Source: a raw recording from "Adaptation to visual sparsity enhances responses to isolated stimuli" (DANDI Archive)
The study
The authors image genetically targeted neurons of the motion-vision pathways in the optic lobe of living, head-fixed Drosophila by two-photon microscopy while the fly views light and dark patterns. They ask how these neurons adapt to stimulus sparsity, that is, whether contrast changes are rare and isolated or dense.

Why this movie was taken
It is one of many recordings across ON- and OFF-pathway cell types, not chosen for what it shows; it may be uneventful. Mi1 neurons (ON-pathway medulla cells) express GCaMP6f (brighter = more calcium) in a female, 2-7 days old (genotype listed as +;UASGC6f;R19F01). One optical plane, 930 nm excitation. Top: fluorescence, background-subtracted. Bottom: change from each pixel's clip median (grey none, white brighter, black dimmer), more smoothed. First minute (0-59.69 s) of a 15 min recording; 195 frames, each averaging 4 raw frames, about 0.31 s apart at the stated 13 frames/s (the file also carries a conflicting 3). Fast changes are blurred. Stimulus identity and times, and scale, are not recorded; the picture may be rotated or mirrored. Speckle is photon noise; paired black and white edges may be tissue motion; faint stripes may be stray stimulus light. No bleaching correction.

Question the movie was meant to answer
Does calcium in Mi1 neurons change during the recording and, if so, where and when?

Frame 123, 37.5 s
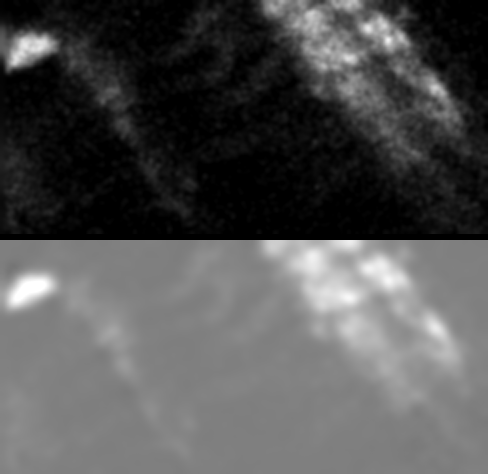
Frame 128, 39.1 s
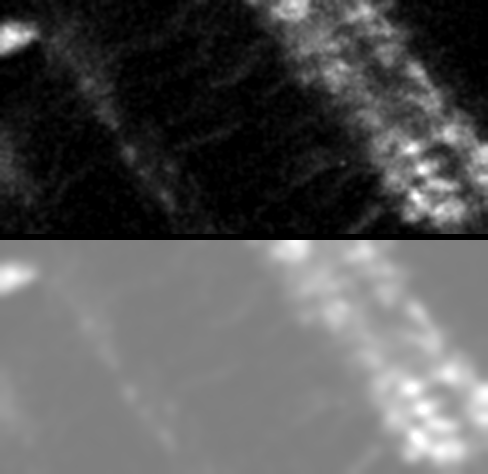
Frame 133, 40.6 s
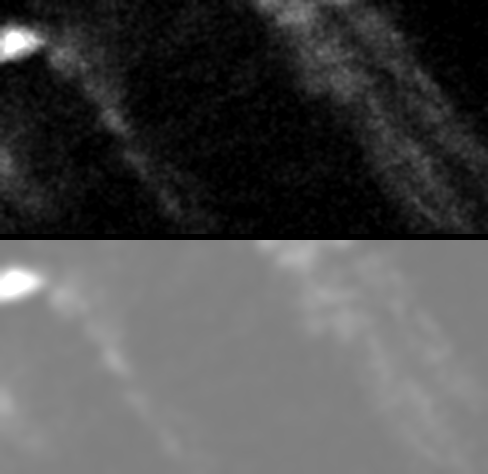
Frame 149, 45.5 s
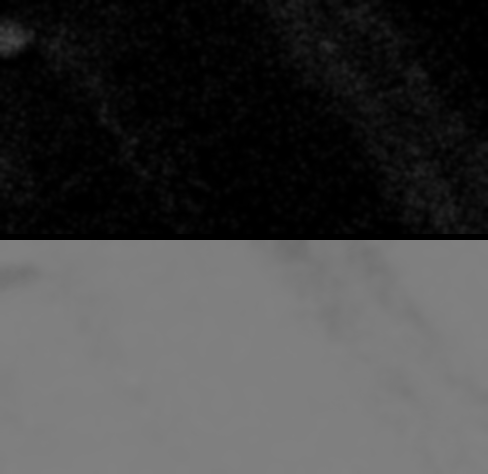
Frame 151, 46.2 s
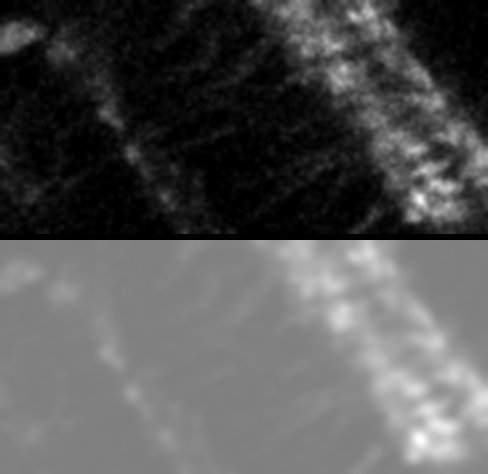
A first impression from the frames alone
One compartment clears calcium about twice as slowly and favours sweeps over brief flashes. Frames: after the second sweep the patch is still clearly raised at 42.5 s, when band and beads are near rest. After the response near 57.5 s it is strong at 58.8 s and still raised at 59.7 s. The notes estimate a time constant of about 1.5 s, against 0.5-0.7 s in the band. During the 2 s rhythm and at 46.2 s the patch is only modestly bright, yet it is among the brightest structures at 37.5, 40.6 and 57.8 s. Inference: slow removal or prolonged entry would produce both the lag and the preference for longer drive, as expected of an integrating compartment. It may instead be a different cell type labelled by R19F01, a bundle with more indicator, or a site whose receptive field is held lit for longer. If it is a Mi1 terminal, the signal reaching T4 could differ in time course from the one in the dendrites.

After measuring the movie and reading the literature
One bright spot dims slowly after brief flashes
In one fly's visual brain, a bright spot at the edge of the picture kept more of its calcium signal than the main band of labelled neurons after seven of seven brief flashes in a train, but we do not know which cell the spot belongs to.

What was not tested comes first. There is no second fly, no stimulus log and no image stack, so neither the cell that owns the patch nor the cause of its slow decay can be settled here. None of the five other movies shows the structure.

What is seen is narrower than the first reader's title. After the seven flashes of the opening train, the bright patch kept a larger share of its peak than the median of 124 band windows in 7 of 7 cases, more than the 95th percentile in 6, and more than every window in 5. The last flash, the only one with a clean tail, gave a decay time of 0.99 s for the patch against 0.45 s for the median band window and 0.74 s for the slowest; 0.78 against 0.42-0.47 s when the baseline is free. So 'about twice' holds for that event.

Several measurements go the other way. The single flash at 46 s does not show the effect, though a moving wave follows it. Timed from each region's own peak over all eleven events, the patch beats the band median in nine and the slowest window in only two; sweep 1 fails. Beads beside the patch are as slow as it is after sweep 1. The preference for sweeps is not special: seven middle-bead windows have ratios as high or higher, and the ratio changes with position in the band. One slow filter fitted on flashes misses the late sweep tails.

Could processing have made it? Clipping affects sweep peaks but not flash tails. Doubling the time averaging leaves the difference, and tracking the patch enlarges it. The patch is cut by the left edge of the crop, and the one-minute excerpt leaves the last decay unfinished. These limit precision but do not explain seven flashes.

The most economical account is a large or heavily loaded compartment with slow calcium handling. It may not be Mi1: processes and a dim, slow blob lie beyond the arc, while the middle and far beads, the likely Mi1 terminals, are fast after the clean flash. That is inference from layout. Slower decay in larger terminals is known from fish bipolar cells (PMC4205119). What remains new is one unidentified patch in one fly. The source paper itself could not be read.

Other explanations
1. A different cell labelled by the driver (about 45%; can be true together with the best explanation). For: thin processes and a dim blob lie beyond the arc, where Mi1 should not extend (established knowledge; layer identity inferred). The blob is slow too (1.20 +- 0.15 s) and sweep-preferring. Against: the blob correlates as well with beads (0.92-0.93) as with the patch (0.90), and it is dim.
2. A true Mi1 terminal with slow removal (about 20%). For: the patch lies in line with the arc. Against: middle and far beads, the likely Mi1 terminals, decay as fast as the band after flash 7 (0.38 and 0.44 s). Near beads are intermediate (0.69 s); a fit puts a share of 0.057 of the patch signal in them, so spilled light is possible, not shown.
3. Receptive field lit for longer (about 15% for the flash result; about 50% as a contributor to sweep tails and ratios). For: the ratio changes with position in the band (rho -0.64) and middle beads match the patch. Against: 7 of 7 flashes. Unsettled without a stimulus log.
4. Indicator saturation or buffering (about 20% contribution). For: heavy indicator load; decay at matched levels differs between events (faster after flash 1, 0.5-1.1 s; 0.7-1.2 after flash 7; 1.0-1.4 after sweep 1). Against: modest flashes already lag.
5. Motion, edge cropping or focus (about 5%). The patch is cut by the left edge, and one frame has a filled border. A tracked window is slower still.

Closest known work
Nearest: PMC4205119 (opened in passages). In fish bipolar cells, small and large terminals of the same cell decay at 1.42 and 2.91 s, in proportion to radius, and large terminals accumulate calcium. Same: about twofold slower decay in one compartment. Differs: identified cells and measured sizes there; unknown cell and no scale here. Left as new: only that such a patch exists in a recording labelled Mi1.
PMC6079023 (opened in passages): Mi1 layers 8-10 calcium with the 19F01 driver; one pooled region, explant, no compartment comparison.
PMC13211874 (opened in passages): Mi1 terminal GCaMP6f responses to full-field flashes, changed by silencing C2; no slow patch in the passages read.
PMC12672718 (search opening only): modelled temporal filtering across optic-lobe neurons.

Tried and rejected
Clipping as the whole cause: rejected, flash tails are unclipped. Coarser time averaging: doubling the averaging left patch 0.90 and band 0.47-0.48 s, so the 4-frame average does not create the difference. Fixed window on a moving patch: rejected, tracking gives 1.24-1.38 s. Level or rest brightness within the band: no correlation with decay. Slowness of the whole arc: rejected for middle and far beads after flash 7. Sweep preference as a special property of the patch: dropped, seven middle-bead windows equal or exceed it. Added filtering made a control target, the band top, fit worse in the whole-movie fit (R2 0.71 falling to 0.68 and lower), so filtering is not rewarded by itself.

